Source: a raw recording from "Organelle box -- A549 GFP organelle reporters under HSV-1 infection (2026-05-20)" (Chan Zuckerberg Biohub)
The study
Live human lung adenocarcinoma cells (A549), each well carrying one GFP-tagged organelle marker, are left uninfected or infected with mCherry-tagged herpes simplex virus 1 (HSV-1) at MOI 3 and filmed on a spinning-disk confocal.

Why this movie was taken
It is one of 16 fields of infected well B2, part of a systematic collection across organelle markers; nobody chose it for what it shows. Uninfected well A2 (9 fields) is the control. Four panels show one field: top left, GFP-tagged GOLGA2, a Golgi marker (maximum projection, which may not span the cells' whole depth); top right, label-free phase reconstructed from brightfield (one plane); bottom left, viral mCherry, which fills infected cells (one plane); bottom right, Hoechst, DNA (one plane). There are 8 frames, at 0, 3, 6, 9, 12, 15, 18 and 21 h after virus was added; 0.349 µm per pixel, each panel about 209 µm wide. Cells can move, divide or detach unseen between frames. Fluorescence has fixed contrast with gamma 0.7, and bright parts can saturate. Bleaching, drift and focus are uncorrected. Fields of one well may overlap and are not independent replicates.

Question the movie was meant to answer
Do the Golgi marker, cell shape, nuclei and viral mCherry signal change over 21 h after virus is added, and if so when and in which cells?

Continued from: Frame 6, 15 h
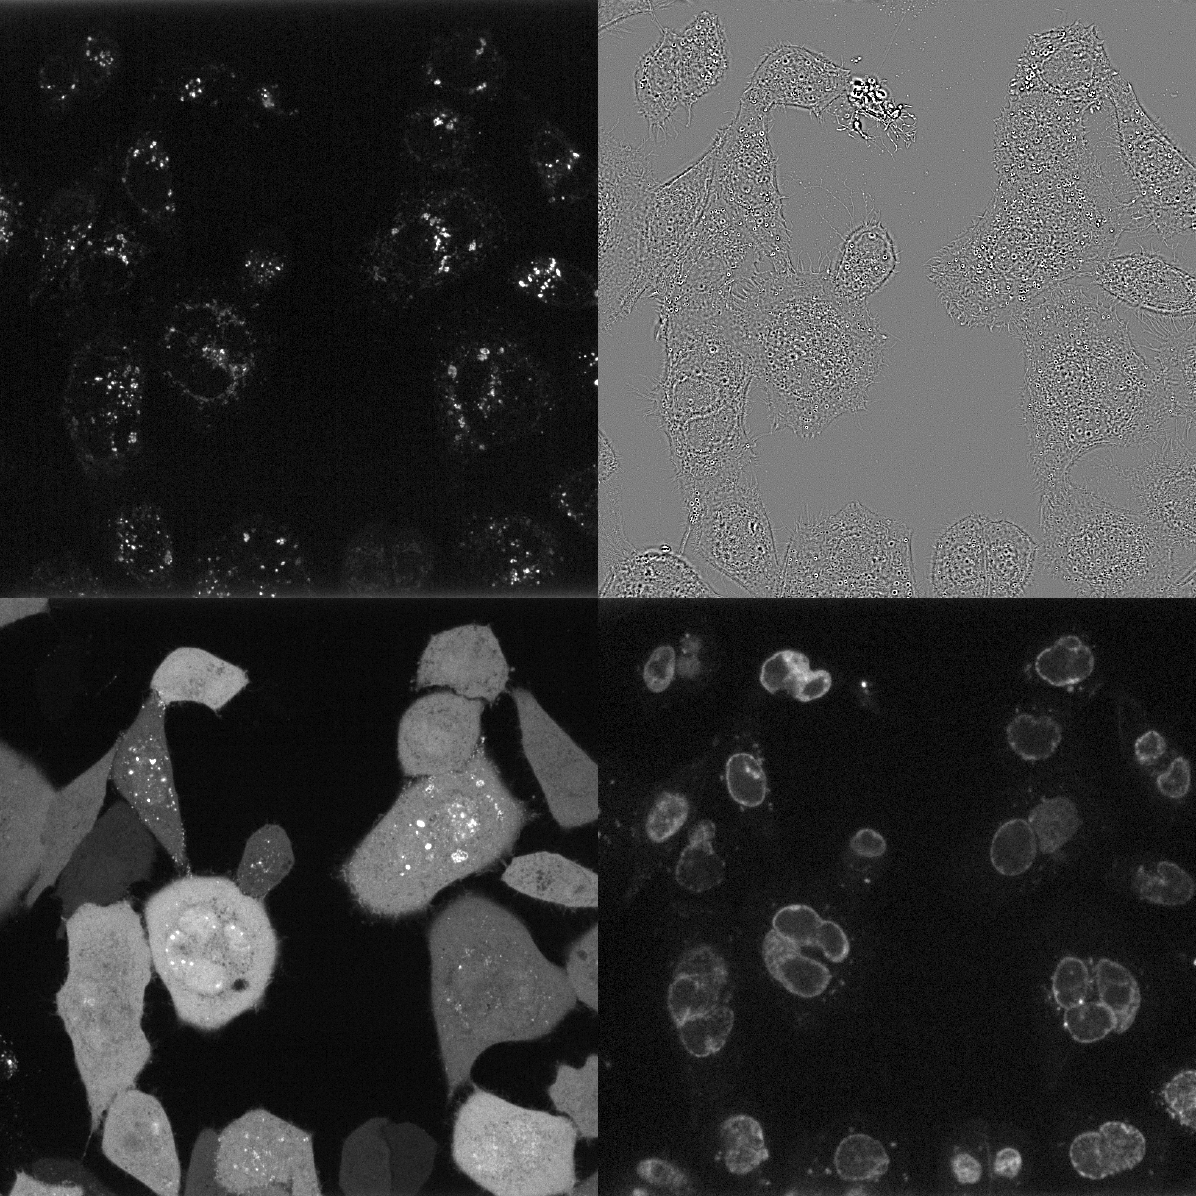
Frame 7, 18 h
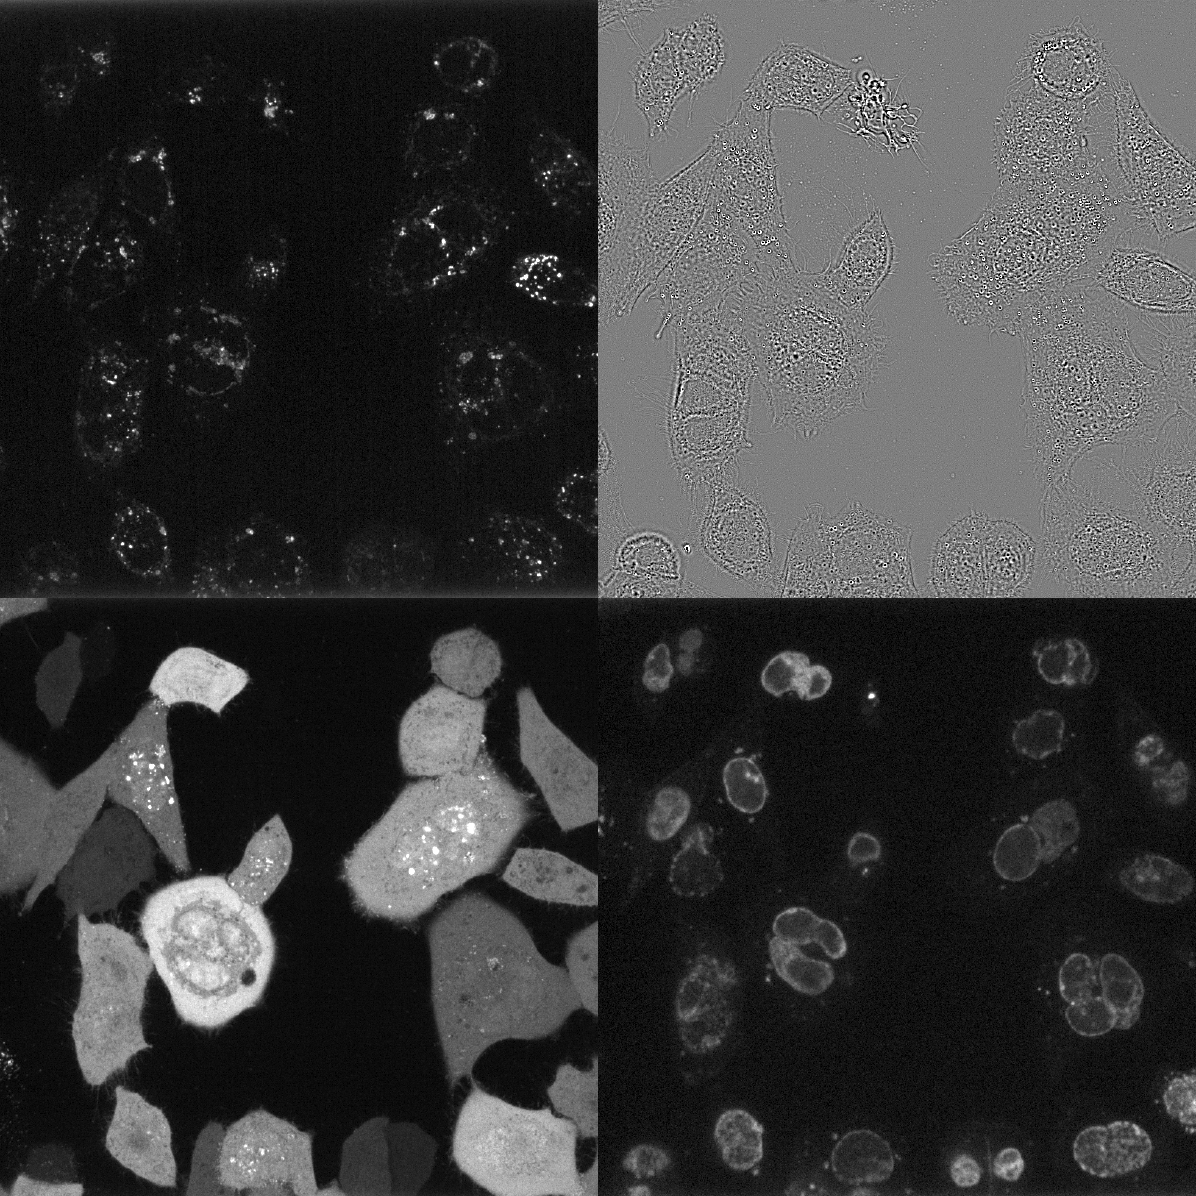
Infection is reaching the last holdouts while late-stage cells reorganise internally. One member of the upper-left pair now has cytoplasmic mCherry and its partner has only a trace, supporting early infection at 15 h. The spindle-shaped cell's GOLGA2 puncta have spread further around its nucleus. GOLGA2 is dimmer in many cells; uninfected fields keep bright clusters to this time, so bleaching alone is unlikely. Dispersal probably contributes, and GM130 itself falls in HSV-1-infected endothelial cells by 24 h (PMC6992570).

In the brightest multinucleate cell, mCherry fills the nuclei and outer cytoplasm but is reduced in a band around the nuclei, where GOLGA2 also lies. Crowded organelle membranes probably exclude the reporter there. The top right-island cell has rounded up with GOLGA2 around its nucleus, and the left-column cell has narrowed as its chromatin rims became patchy, perhaps from weakening adhesion and nuclear damage, or a focus change.

mCherry bodies multiply in the small cell, mostly beside its nucleus. In the narrow cell they now concentrate over the nucleus, with fewer at the margins, weakening my surface-transport idea. Those along its nuclear edge coincide with GOLGA2 puncta, so some viral protein probably collects at or beside Golgi fragments. The weakly labelled lower pair stays two separate cells.

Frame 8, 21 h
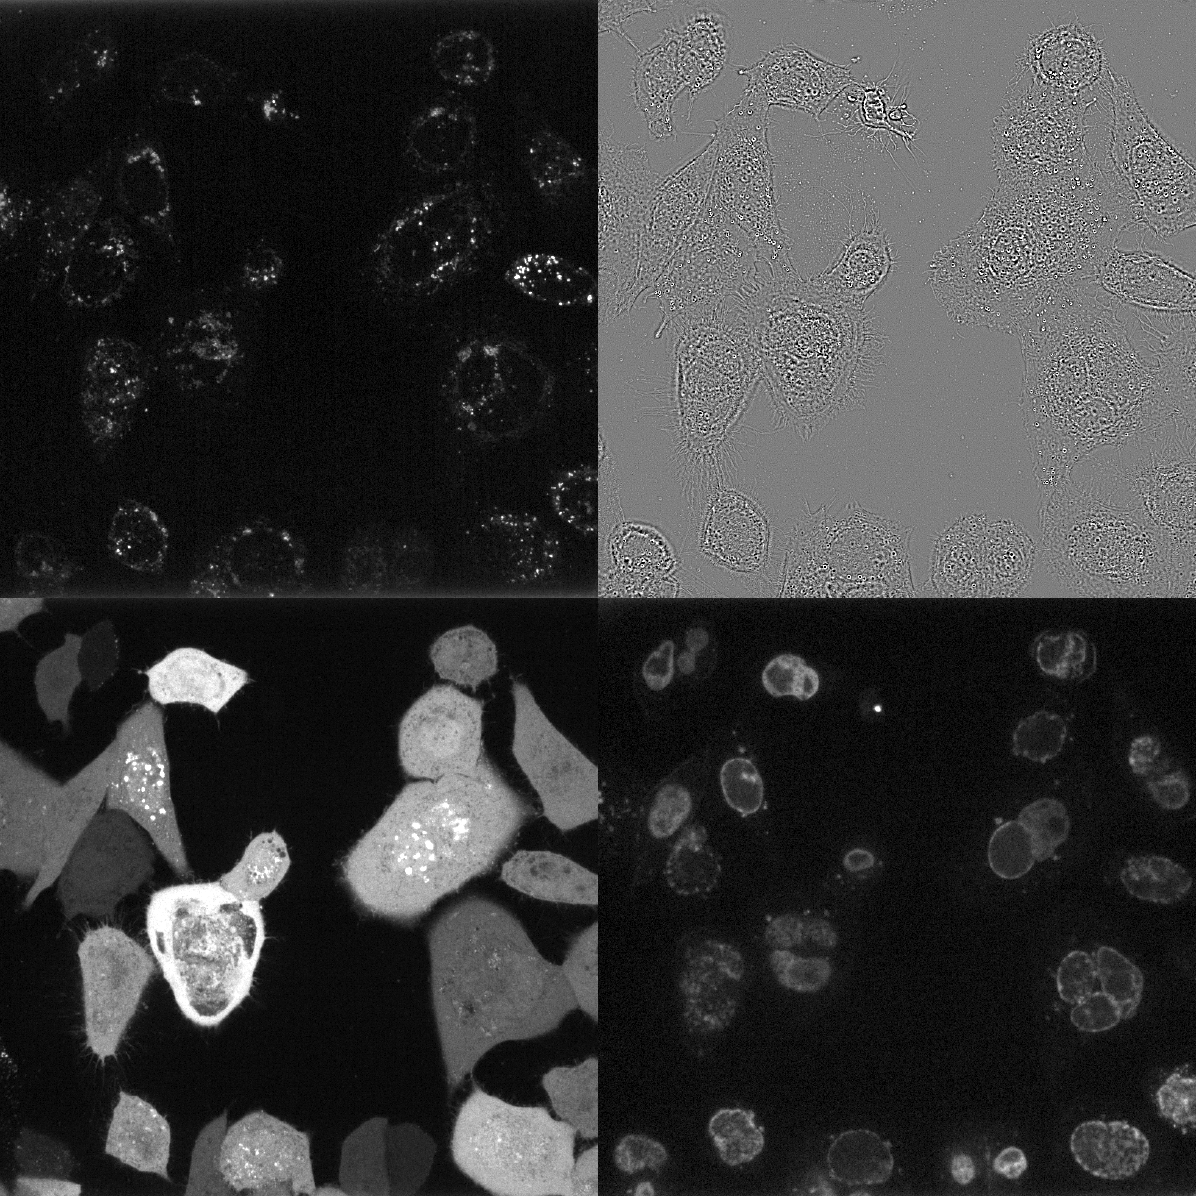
Late infection is now changing cell architecture, most strikingly in the brightest multinucleate cell. It has contracted, leaving retraction fibres around it. mCherry is saturated at its periphery but depleted across the centre, with large empty-looking zones beside the nuclei, and its sharp Hoechst rims have blurred. Crowded membranes alone explain this less well than at 18 h: vacuoles or swollen compartments may be forming, with nuclear damage, though cell thickening could put the nuclei out of plane.

The left-column cell has pulled in to a fibre-edged wedge, and the small cell has shortened around a smaller nucleus with new mCherry-free vacuole-like spots. Both suggest failing adhesion and cytoskeletal tension. The right trinucleate cell stays spread with rimmed nuclei, so multinucleation does not by itself set when cells contract.

The last upper-left cell is now weakly but clearly mCherry-positive. The spindle cell's GOLGA2 remains in puncta, now ringing the nucleus. Most infected cells are still attached at 21 h. Uninfected fields have meanwhile divided and grown nearly confluent, keeping GOLGA2 clustered and nuclei without such rims. This supports HSV-1 infection as the cause of Golgi breakup, chromatin rims and failure to spread, although it is one well against another.

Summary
HSV-1 delivers its genome to the nucleus, expresses genes in waves, replicates DNA there and uses host membranes to assemble virions. At 0-3 h the A549 cells showed no mCherry, and most kept a compact juxtanuclear GOLGA2 cluster. By 6 h mCherry appeared unevenly, many nuclei had Hoechst rims around dark interiors (probably replication compartments displacing chromatin), and GOLGA2 began breaking into puncta. Some cells had narrowed from 3 h; a rounded cell re-spread by 12 h. Nuclei gathered in shared, mCherry-filled cytoplasm from 6 h, and a boundary between two cells vanished by 12 h, suggesting fusion, but the lower pair stayed separate throughout. mCherry filled most cells by 9 h; the upper-left pair became clearly positive only at 18-21 h. GOLGA2 scattered in more cells through 9-18 h. Late on, some cells rounded or contracted, leaving retraction fibres, and some chromatin rims became patchy or blurred by 21 h. Most infected cells stayed attached.

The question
Largely answered. Viral mCherry is absent at 0-3 h, detectable at 6 h, widespread at 9-12 h and levels off at 18-21 h. Chromatin rims appear at 6 h and sharpen by 12 h. About 95% of bright GOLGA2 area lay in large clusters at 0 h, 83% at 6 h, 40% at 12 h and 25% at 21 h; three uninfected fields stayed at 92-97%. The spindle cell lost its ribbon by 6 h, as mCherry appeared, while the brightest multinucleate cell, with similar mCherry then, kept a cluster until 12 h. Breakup therefore does not simply follow mCherry level. In one late-starting cell, rim formation and Golgi loosening (15 h) preceded strong mCherry. Late contraction affects only some cells (15-21 h). Uninfected cells divided and spread from about 60% to over 90% coverage, whereas this field stayed near 65% with no mitosis visible. The controls also keep bright GOLGA2, so bleaching alone does not explain the dimming. One well per condition and 3 h gaps limit cause and timing.

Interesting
1. Cells probably fuse from 6 h, pooling nuclei and GOLGA2. This could reflect a fusogenic strain or viral glycoproteins acting early; gB mutations that destabilise its prefusion form cause syncytia in other work (PMC8472851). Confidence is moderate, because overlap or earlier multinucleation could contribute: two nuclei of the right cell already shared a GOLGA2 cluster at 0 h. Mix cells carrying two cytoplasmic dyes, image every few minutes, and block gB or gH.

2. mCherry first collects in fine puncta over nuclei (6-12 h, depending on the cell). Larger bodies appear later, partly ring-like in the fused right-island cell, beside the nucleus in the small cell, and coinciding with GOLGA2 at the nuclear edge of the narrow cell (18-21 h). They could be replication-compartment proteins followed by envelopment membranes. I am sure they exist but not what they are. Identify the tagged protein, take z-stacks, and stain for ICP8, capsid and membrane markers.

3. The brightest multinucleate cell loses mCherry from a zone around its nuclei at 18 h, with empty-looking spaces at 21 h. Swollen compartments or vacuoles could exclude the reporter. Confidence is low, since thickening and single-plane imaging may contribute. Test with z-stacks, ER and lysosome markers, and correlative electron microscopy.

